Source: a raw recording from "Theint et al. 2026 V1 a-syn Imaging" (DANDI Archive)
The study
Lewy body dementias involve alpha-synuclein aggregates in cortical neurons and impaired visual perception. Thy1-jRGECO1a mice were injected in primary visual cortex (V1) with alpha-synuclein pre-formed fibrils, which seed aggregates, or a control solution, and imaged awake through a cranial window over the following months.

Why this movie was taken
One of many recordings of spontaneous or grating-evoked activity. This one is spontaneous: awake, head-fixed, black screen, 7 months after injection, upper layers of V1; depth not given. The file does not say whether this mouse got fibrils or control. Two-photon imaging of jRGECO1a, a red calcium indicator that brightens in neurons and their processes when they fire; aggregates are not reported. Left: fluorescence, fixed contrast. Right: same field, dF/F against each pixel's 30th percentile in the clip, black 0% to white +62%, smoothed; faint flickering grain is photon noise. Excerpt of 59.6 s from a longer recording (raw frames 2210-2809 of 3000, 10 Hz), 4 averaged per frame, so 0.4 s per frame; 1.1 µm per pixel. In-plane shifts were aligned; motion in depth remains; bleaching is uncorrected.

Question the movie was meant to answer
What spontaneous activity occurs in this field without visual stimulation, where and when, as part of asking how alpha-synuclein pathology affects cortical activity?

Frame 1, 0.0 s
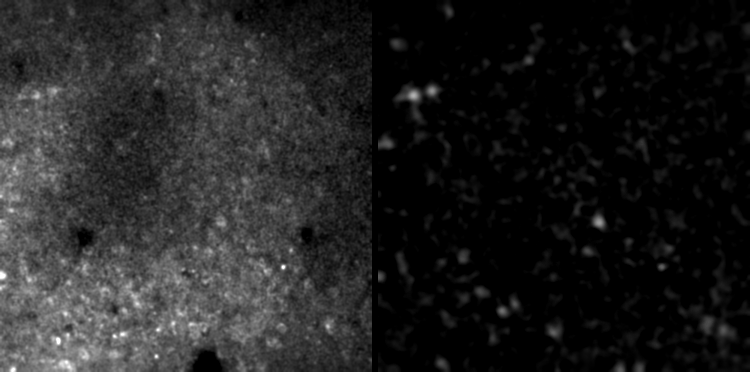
The tissue is upper-layer V1 of an awake mouse, where pyramidal neurons carrying the Thy1-driven jRGECO1a lie in a dense felt of their own dendrites and axons. When a neuron fires, voltage-gated channels let calcium in, jRGECO1a binds it and brightens, and the signal decays as calcium is pumped out. In other Thy1-jRGECO1a mice, the half-decay in V1 neurons was only about 110-180 ms (PMC6181368), so one 0.4 s frame pools spikes rather than resolving them, and a cell that stops firing can fade within a frame. The diffuse glow is mostly neuropil, and the small sharp-edged holes are probably blood vessels, which lack indicator; the broad dim zones may be shadows of surface vessels or patches of weaker expression. With a black screen, firing should come from recurrent cortical, thalamic and arousal-related input. The experiment asks whether alpha-synuclein seeding alters that activity, but this mouse's treatment is unknown and aggregates are invisible here.

At this moment the network is in a sparse, low-activity state. A few soma-sized spots, roughly 10-20 µm across, stand above their own baseline: a close pair on one flank, one cell near the centre, and weaker ones scattered through the brighter-expressing region. Most neurons and the neuropil sit near baseline, so no population-wide event is under way. Some bright puncta in raw fluorescence show little dF/F, so brightness there does not itself mean firing.

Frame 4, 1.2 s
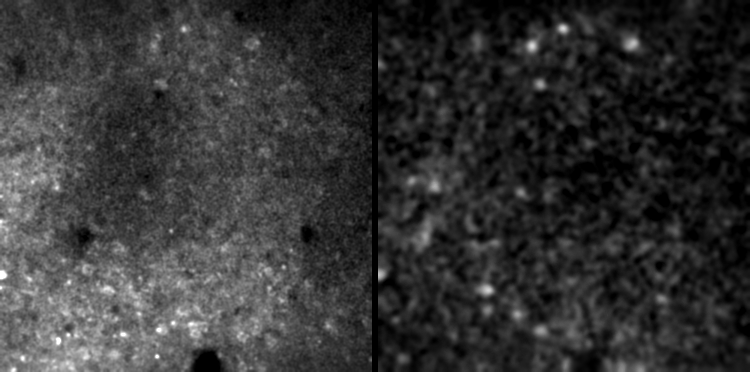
The network is leaving its quiet state: a weak, widespread rise in calcium now accompanies a changed set of active cells. The flank pair and the central cell fade within about 0.4-0.8 s, as expected when firing stops and calcium is cleared. At 0.4 s most of the tissue is at its dimmest so far. By 0.8 s the neuropil has brightened, mainly in the lower half, and by 1.2 s the rise spans the whole field at roughly 10% above the low point, with new soma-sized spots near the upper margin and in the lower left.

Because neuropil pools calcium from many dendrites and axons, this probably reflects shared input, such as an arousal or movement-related shift, reaching many processes while few somata fire strongly. In mouse V1, neuropil signals are coherent over at least 200 µm (PMC5519560), which fits a rise across this field. The uneven start may be a real difference in recruitment, but two frames cannot establish a travelling wave. The focal plane does shift: somatic detail changes and a steady bright punctum in the lower right dims. That shift is already present at 0.4 s, when the neuropil is darkest, so it does not explain the rise by itself, although some of the new spots may be cells brought into focus.

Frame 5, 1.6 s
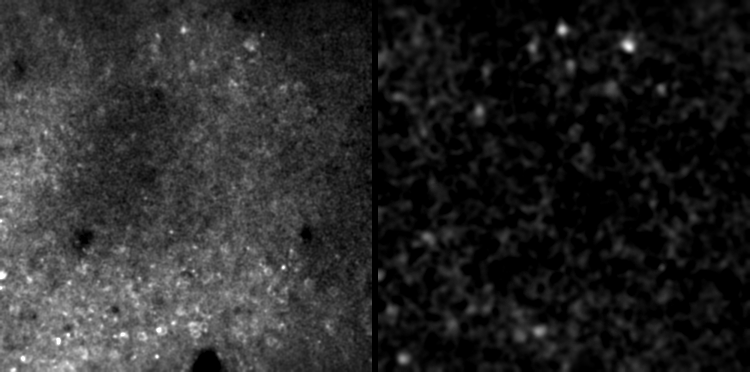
The widespread calcium rise loses most of its amplitude within one 0.4 s frame, and the network returns to sparse activity with a few neurons still above baseline. The neuropil falls across the whole field but stays a little above its level before the rise, while most of the lower-left cells, including the brightest one there, drop to baseline. In contrast, one cell near the upper margin brightens further, a neighbour stays bright, and a cell near the large lower vessel holds its signal. These cells are probably still firing, or clearing calcium from a larger burst, so they outlast the shared event.

A one-frame fall is compatible with shared input ending, because this indicator can clear most of its signal in 0.4 s. The focal plane also returns at this moment: somatic detail and the steady lower-right punctum recover, and a bright spot with a dark hole beside it, seen at 1.2 s, disappears. Some of the transient lower-left "cells" may therefore have been structures passing through focus. The persistent cells are better candidates for real spiking.

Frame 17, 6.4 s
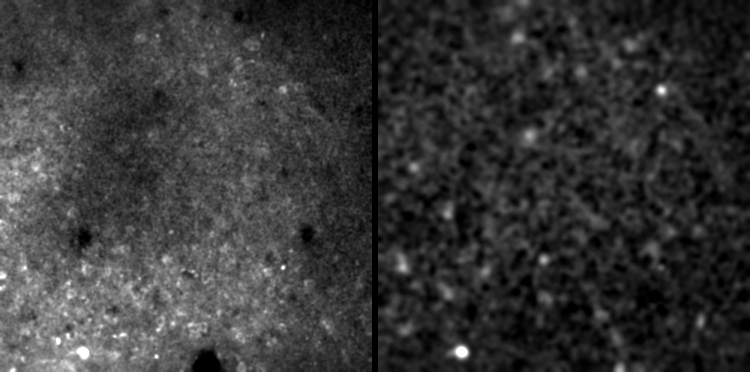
V1 first falls nearly silent, then individual neurons fire strongly again and a field-wide rise joins them. The upper-margin cell dims by 2.4-2.8 s and is at baseline by 3.2 s, a decline consistent with firing stopping and calcium being cleared, which supports reading it as real spiking. A ring-shaped neuron near the large lower vessel is briefly bright at 2.4 s. No soma stands out at 3.2 s, when neuropil is also at its lowest so far. A modest diffuse rise comes and goes around 4.0 s.

A neuron at the lower margin, beside the large vessel, climbs from 4.4 s to a peak at 5.2 s. At 5.6 s a neuron in the upper right, only weakly active earlier, brightens sharply and is bright again at 6.4 s. A lower-left neuron then becomes the brightest in the field, intense in raw fluorescence too, so it probably fired a burst. Their different onsets suggest separate recruitment rather than one synchronous event.

The neuropil rise at 6.4 s, about 10%, probably reflects shared synaptic input. Somatic detail elsewhere and the steady lower-right punctum do not change with it, so a depth shift is an unlikely cause.

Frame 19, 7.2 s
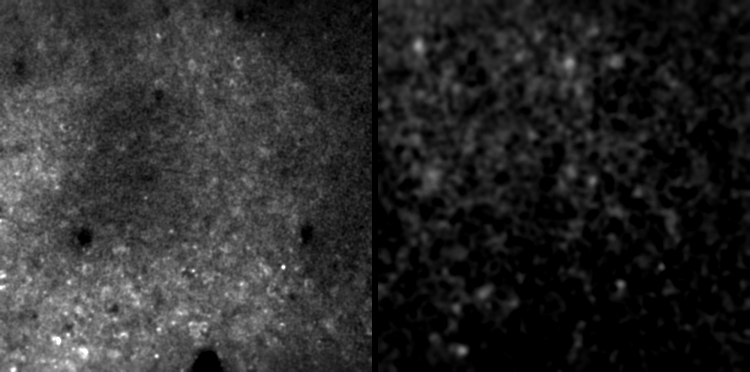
The episode winds down over two frames, cell by cell and unevenly across the tissue. The upper-right neuron is already weak at 6.8 s, while the lower-left neuron stays intensely bright and a neuron near the upper-left margin flares. Their staggered timing fits separate firing rather than one shared event.

By 7.2 s the lower-left neuron has lost at least half of its signal and the upper-left one has dimmed only a little. In other Thy1-jRGECO1a mice the signal halves in about 110-180 ms (PMC6181368), so such a loss in one frame is what calcium clearance should produce once firing stops. The lower-left soma also changes from a solid bright profile to a ring, as expected when a cell dims from the top of the display range and its indicator-poor nucleus shows again. Somatic detail elsewhere stays stable, which supports the burst.

The neuropil across the lower tissue is back near baseline, while it remains about 9% up toward the upper left. Shared drive may therefore have lasted longer there, although one frame cannot show why the regions differ.

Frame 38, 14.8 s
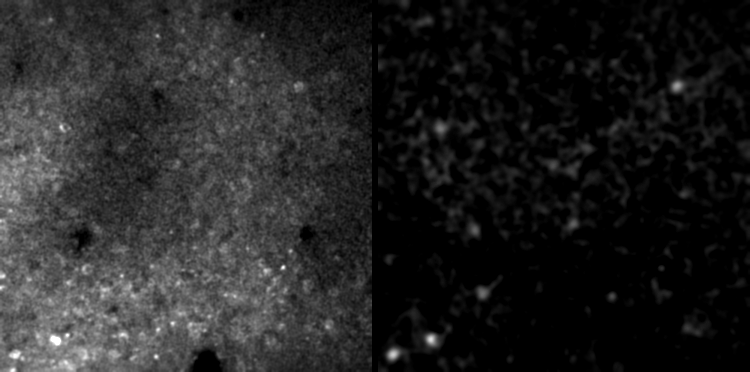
The network keeps alternating between sparse firing and near-silence, with different neurons carrying each episode. At 8.4 s two adjacent neurons on the left flank brighten together, alongside a lower-left neuron at the site of the 6.4 s burst, over a faint widespread neuropil rise. Its return makes repeated spiking there more plausible.

By 9.6 s these signals are gone and one neuron near the right margin stands out. The upper-right neuron that was active at 5.6-6.4 s fires strongly again at 10.4 s, and after a near-silent frame at 10.8 s a neuron just beside the large lower vessel gives the strongest event of this stretch, peaking at 11.6 s with weaker frames either side. This rise and decay fits a burst. No soma is strongly active at 12.4 s, and by 13.6 s the neuropil is at its darkest of these seconds, with only a few weak cells, so ongoing drive is probably low.

At 14.8 s an upper-right neuron and two lower-left neurons are bright while the surrounding neuropil stays dim, which argues against a strong shared drive. One of that pair was already visible in raw fluorescence, so it may have spiked, but the steady lower-right punctum dims briefly in this frame, so a small shift of the focal plane may contribute.

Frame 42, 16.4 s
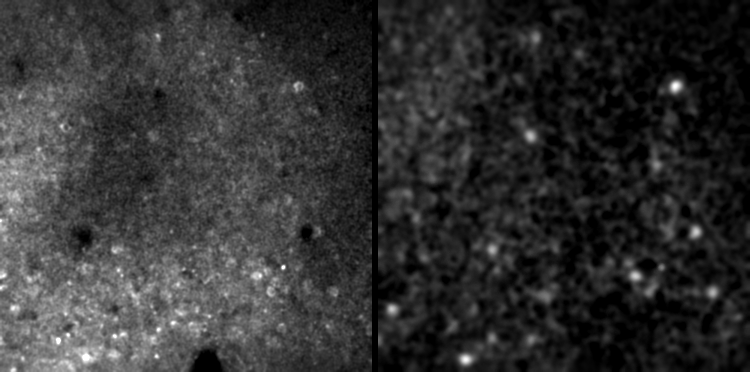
V1 passes through another near-silent spell, then many scattered neurons brighten almost together. By 15.2 s the lower-left pair is back near baseline and the neuropil is very dark. The upper-right neuron fades more slowly and is lost in the background at 15.6 s. It returns at 16.0 s, as a faint neuropil signal builds toward the upper left, and is the brightest or nearly the brightest cell at 16.4 s. By then a central neuron, one beside the right-hand vessel and several lower neurons have also risen, over a diffuse increase that is about 10% in the upper left and 4-8% elsewhere.

A shared input could recruit separate neurons this way, with recurrent excitation helping. Several somata, including the one beside the vessel, show ring profiles, which is how a calcium-loaded soma looks because this indicator is largely kept out of the nucleus. Somatic detail elsewhere and the steady lower-right punctum do not change, so there is no clear sign that the plane moved. This makes a brief, loosely synchronous event the more likely reading. The upper-right neuron's signal began returning one frame before the widespread rise, so it was probably already firing.

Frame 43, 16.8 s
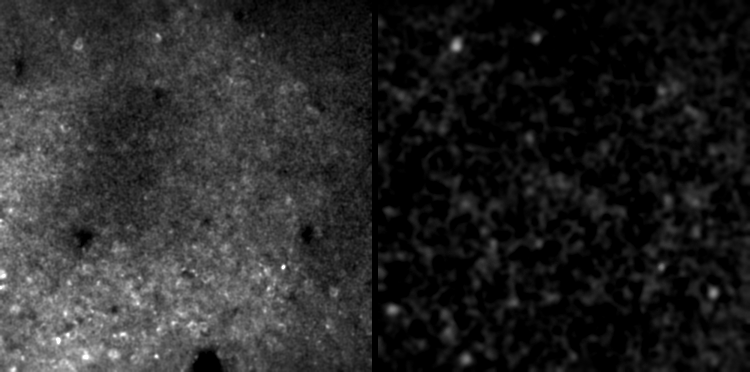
The near-synchronous episode collapses within one 0.4 s frame, and only a few neurons keep a raised signal. The upper-right neuron drops from the brightest cell to a weak remnant, the central and lower neurons fade, and the neuropil falls from about 7% to 2% above baseline, including toward the upper left. With an indicator that halves in under 200 ms in other Thy1 mice (PMC6181368), this is how firing that stops together should look. Somatic detail across the field is stable between the two frames, so calcium clearance explains the loss better than tissue moving in depth, and renewed spiking in the upper-right neuron stands.

A neuron near the upper-left margin now brightens, with a clear ring profile, while its surrounding neuropil dims, so it probably fired on its own. The small upper-margin spot and a neuron near the right margin keep their signals, which fits continued firing or calcium from a larger burst. The network therefore does not switch off as a whole: shared activity ends while individual cells carry on.

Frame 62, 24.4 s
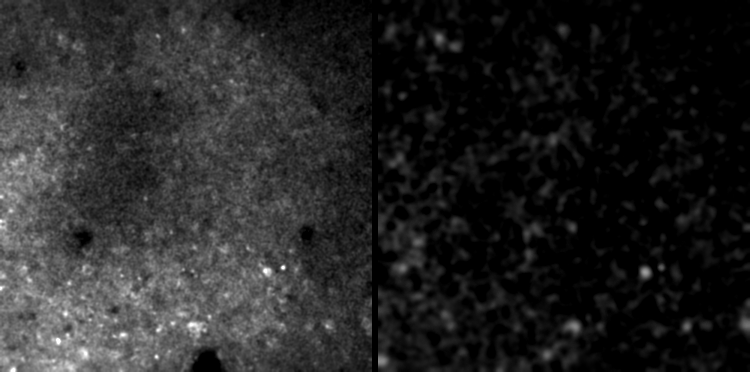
V1 fires in brief single-cell episodes, sinks into its deepest lulls so far, then returns through largely different neurons. A central neuron flares at 17.2 s over a diffuse rise, one beside the left vessel at 18.0 s, and a lower-right one at 18.4 s. At 18.8 s the neuropil reaches its lowest level so far, and after a partial recovery it is almost as low at 20.8 s, with almost every soma near baseline, so shared drive is probably low.

The calcium rise at 22.0 s is confined mainly to the upper tissue, alongside a bright upper-left neuron; the neuron near the right margin that was active at 16.8 s lights up again at 22.4 s. The strongest firing comes at 23.2-24.0 s, when a soma at the lower right edge and another above the large lower vessel become intense over a field-wide rise. By 24.4 s the edge soma has dimmed and another lower-right soma is bright, clearly in raw fluorescence too. This turnover fits staggered recruitment, but somatic detail starts to drift across the field from 23.2 s, so a slow change of focal plane may bring some cells into view.

A tiny spot beside that last soma stays bright even through the lulls and ignores the neuropil rises. That is unlike spiking; jRGECO1a held in lysosomes, as seen in other mice of this kind (PMC6181368), or autofluorescent material would behave this way.

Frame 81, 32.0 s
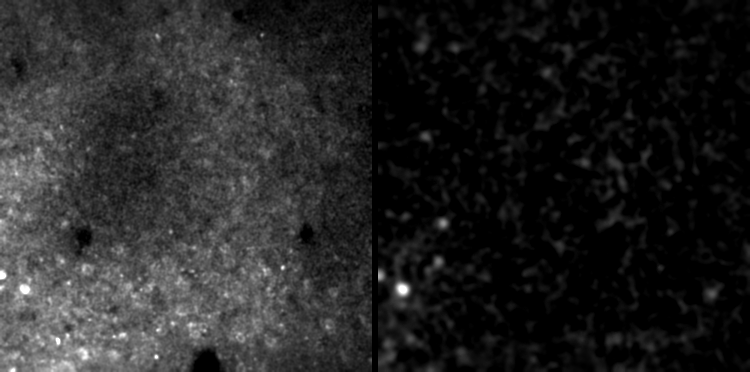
V1 cycles through weak, diffuse calcium rises, with a few neurons leading each, before one lower-left neuron fires strongly against quiet neuropil. A central neuron builds from 24.8 s and peaks at 25.6 s, over a rise that is clearest in the lower tissue. The field is almost silent at 26.8 s, and a few somata return weakly at 28.0 s. A stronger rise covers the field at 29.2 s, following three scattered neurons that brighten at 28.8 s, and partly persists at 29.6 s. Another peaks at 31.2 s with one left-flank neuron intense, possibly reflecting modest shared input.

At 32.0 s the neuropil has quieted, but a lower-left neuron is intense in both raw fluorescence and dF/F, with two weaker cells nearby. The focal plane is steady here, so this suggests a local burst without field-wide drive. A soma at the left margin is raised in most frames from 28.4 s but drops near baseline at 30.0 s, which fits repeated firing.

The tiny lower-right spot stays bright in raw fluorescence but its dF/F has slid toward zero as somatic detail drifted up to about 25 s. It behaves as a stable structure moving slightly out of focus rather than as persistently raised calcium.

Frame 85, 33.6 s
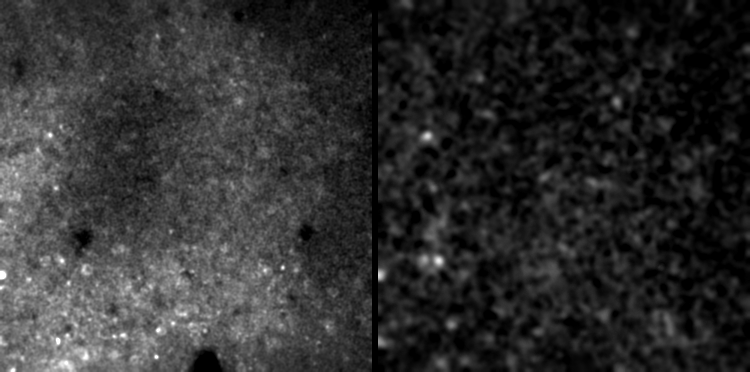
The strong lower-left signal ends and activity passes to other neurons, while a diffuse calcium rise builds, strongest in the left tissue. The bright neuron dims only slightly at 32.4 s, keeps about a third of its signal at 32.8 s and is near baseline by 33.2 s. This is a decay that fits ended spiking and calcium clearance, and it supports the burst at 32.0 s; somatic detail elsewhere is steady throughout.

A left-flank neuron, the one that was intense at 31.2 s, instead climbs from 32.8 to 33.6 s, which fits repeated firing. Further down the flank, one neuron of a neighbouring pair leads at 33.2 s; by 33.6 s it has dimmed slightly and its partner, weakly active at 32.0 s, is brighter. The staggered order may reflect separate recruitment or local excitation, but cannot show a connection between them. A signal along the right-hand vessel at 32.8-33.2 s is less secure, since a moving vessel edge could produce it.

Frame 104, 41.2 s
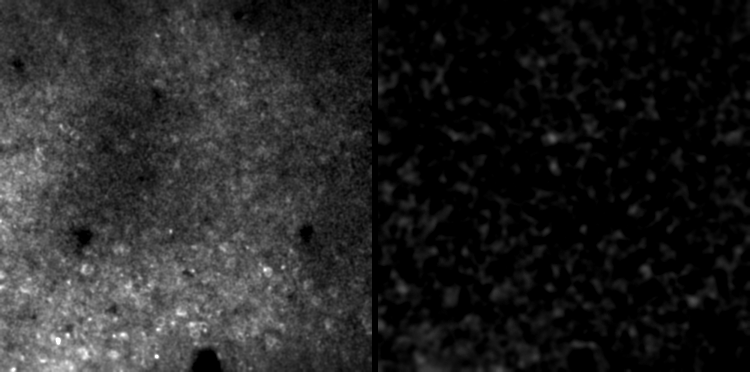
V1 enters its longest stretch of raised calcium so far, then falls quiet. Neuropil sits roughly 6-9% up for much of 33.6-40.0 s, dipping near 36.4 and 38.4 s and peaking again at 35.6, 37.6 and 39.2 s. Such repeated field-wide surges probably reflect sustained shared drive, for example an aroused or moving state, which was not recorded here.

Different cells take turns on this background. The central neuron seen at 0.0 s fires at 34.4 s, and a lower-central neuron is intense in raw fluorescence and dF/F at 34.8 s beside a central pair. A lower-margin neuron follows at 35.6 s, one in the lower-left corner at 36.4-36.8 s, and one near the right margin at 36.8-37.2 s. The left-margin soma, raised since 30.4 s, falls to baseline by 36.0 s, as expected when firing ends.

At 37.6 s a lower-central cluster brightens; one cell above the large vessel lasts to 38.4 s. By 38.8 s the rise is stronger in the upper tissue, where right-central neurons lead. This could be shifting recruitment.

By 41.2 s almost no soma is active, so firing is as sparse as at 20.8 s, but the neuropil stays about 5% higher than it was then. Bleaching would lower rather than raise that floor; slow drift of the focal plane could contribute.

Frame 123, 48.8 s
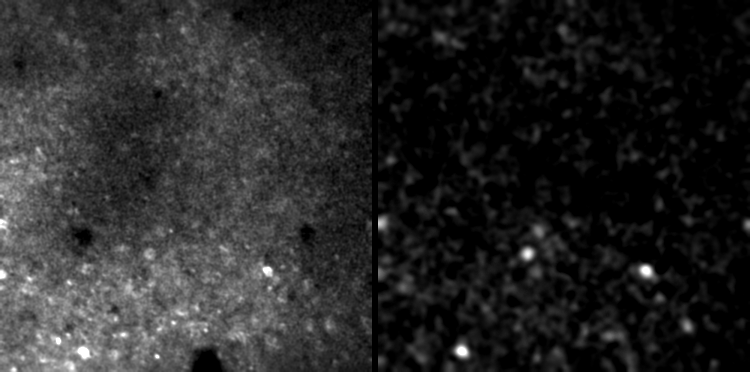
V1 climbs out of its lull through brief, selective episodes, and two neurons take part together twice. A lower-central neuron and the lower-right soma beside the tiny stable spot, about 130 µm apart, brighten at 42.0-42.4 s, are near baseline by 43.6 s, and return together, stronger, at 48.8 s. This could reflect a shared input or a loosely linked ensemble, though two coincidences here could still be chance.

Other cells carry the episodes between. A right-central neuron gives the strongest signal at 44.0-44.4 s, joined at 44.4 s by a left-flank neuron raised on and off since 43.6 s and by two lower-left cells. By 44.8-45.2 s one of those lower-left neurons dominates, beside a weaker central pair and over a faint diffuse rise. A lower cell at 42.8 s and a different lower-right neuron at 46.4-46.8 s each appear as somatic detail across the field briefly shifts, so a change of focal plane may add to them. Another near-silent moment follows at 47.2-47.6 s.

The left-margin soma then fires at 48.0-48.4 s, and at 48.8 s a lower-left neuron, at the site active at 6.4 s, is also bright while most neuropil stays dark. The lower-left and lower-right somata were already visible at 41.2 s, so calcium entry during firing explains their brightening better than a depth shift does.

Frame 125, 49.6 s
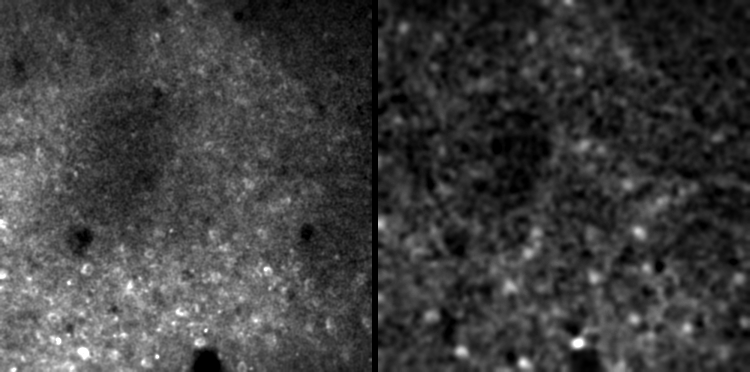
The firing of 48.8 s winds down cell by cell, and the largest field-wide calcium rise so far then spreads across the tissue. The lower-central and lower-right neurons that brightened together both dim gradually through 49.2 s; the lower-right soma holds its peak slightly longer and then loses most of its signal by 49.6 s. They therefore overlap closely without being locked frame by frame. The lower-left neuron dims more slowly and is still bright at 49.6 s. An upper-left pair is briefly raised at 49.2 s.

At 49.6 s the neuropil is about 12% up and many scattered somata brighten at once, most strongly one beside the large lower vessel, while the dim left-central zone changes less. Shared synaptic or arousal-related input could produce this, and in mouse V1 neuropil is coherent over at least 200 µm (PMC5519560). Many somata also show ring profiles, which is expected when calcium-bound indicator fills the cytoplasm around a dark nucleus. Somatic detail elsewhere changes little more than it does between ordinary frames, so a depth shift is at most a minor contributor. The rise is probably real shared activity.

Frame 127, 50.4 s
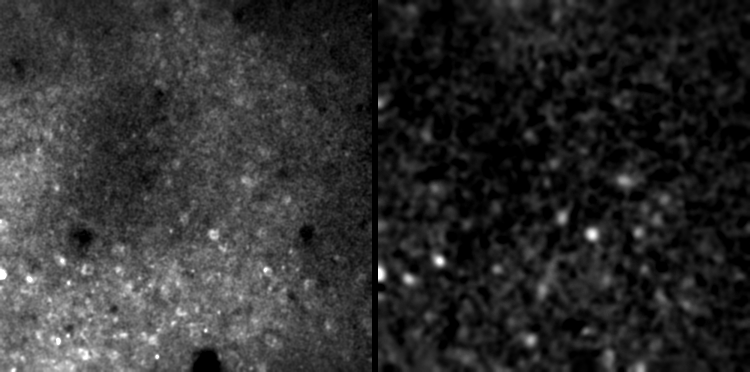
The diffuse calcium rise fades stepwise over two frames, and firing passes to a few neurons that take turns. The neuropil falls from about 12% to 9% at 50.0 s and 6% at 50.4 s, so it is halved but still raised, while the neuron beside the large lower vessel fades in step. This graded decline, slower than the collapse at 16.8 s and slower than the indicator's own clearance, suggests shared drive that tapers rather than stops.

More somata are active at 50.0 s than at any earlier moment. A neuron at the upper margin flares for one frame, as does the upper cell of a close right-central pair. The lower cell of that pair was already raised at 49.6 s, peaks at 50.0 s and remains visible at 50.4 s, a rise and decay that supports real spiking.

By 50.4 s a central neuron leads, along with two lower-left neurons and a soma at the left margin. The central cell was weakly raised in the two frames before, and its ring becomes clear as it brightens, which fits calcium filling the cytoplasm. These cells probably keep firing selectively as the shared rise falls away.

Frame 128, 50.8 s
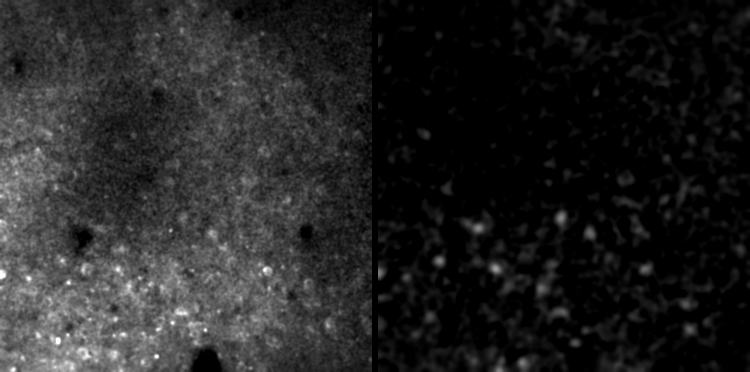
The selective firing of 50.4 s fades within one frame, and V1 falls back to a lull with only a few weakly raised neurons. The central neuron loses more than half of its signal and its clear ring profile, the left-margin soma dims, and one lower-left neuron drops. The neuropil falls back to baseline, most completely through the upper-left tissue. Ended spiking followed by calcium clearance is enough to explain these losses, because the indicator can lose most of its signal in 0.4 s. Some remaining signals are crescent-shaped, as parts of ring-like somata would be, and somatic detail across the field stays steady, so a field-wide depth shift is not needed.

A small neuron just beside the central one keeps most of its signal, which fits continued firing. A lower-left neuron, dimmer at 50.4 s and already visible in raw fluorescence, brightens modestly against falling neuropil, so it may have fired. The new spot at the left vessel's edge is more doubtful, since a local movement of the vessel border could produce it.

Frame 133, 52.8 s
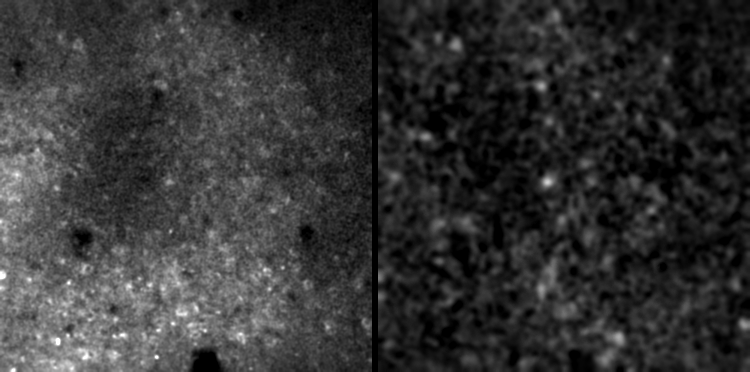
V1 activity passes from a left-sided group to other scattered neurons while a calcium rise spreads through the neuropil. The lower-left neuron that had brightened modestly at 50.8 s becomes intense at 51.2 s, joined by a left-flank neuron, a second left-margin soma and spots beside the left vessel. It falls sharply at 51.6 s, returns at 52.0 s and is lost again at 52.4 s. The main vessel-edge spot follows the same on-off sequence. Repeated bursts driven by a common input could do this, and these two sites were also active together at 44.4 s, but a small local movement beside the vessel could modulate both. The left-margin soma instead declines steadily from 51.2 to 52.4 s, so the whole plane is not moving in and out of focus.

The small central neuron is still raised through 52.0 s, which fits continued firing. A different central neuron, at the site active at 25.2-25.6 s, builds from 52.4 to 52.8 s, suggesting new spiking, as the neuropil climbs to about 8% above baseline across the field. Shared input probably contributes to that rise, since somatic detail elsewhere does not show a matching shift.

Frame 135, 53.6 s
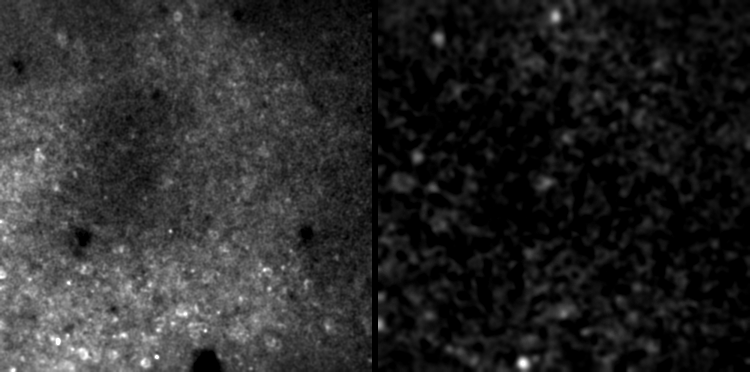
The field-wide calcium rise subsides over two frames, and activity narrows to a few neurons. The neuropil falls from about 8% to 6% at 53.2 s and 3% at 53.6 s, a little above baseline, most completely through the left-central tissue. Falling shared input followed by calcium clearance could produce this graded decline.

A neuron at the lower margin, beside the large vessel, instead climbs over both frames against the falling background, which fits repeated firing. In the upper-left pair, the cell that led at 52.8 s fades as its partner brightens and stays raised, so the two are probably recruited separately.

The central neuron loses more than half of its signal by 53.2 s but remains weakly raised at 53.6 s. That is a loss calcium clearance can produce in one frame, with some continued firing to hold the remainder, so new spiking there at 52.8 s remains likely. The upper spot beside the dark hole fades over the same two frames. Ring profiles are visible at the upper margin and lower left, but the broader pattern of somata is steady, so a depth shift need not be involved.

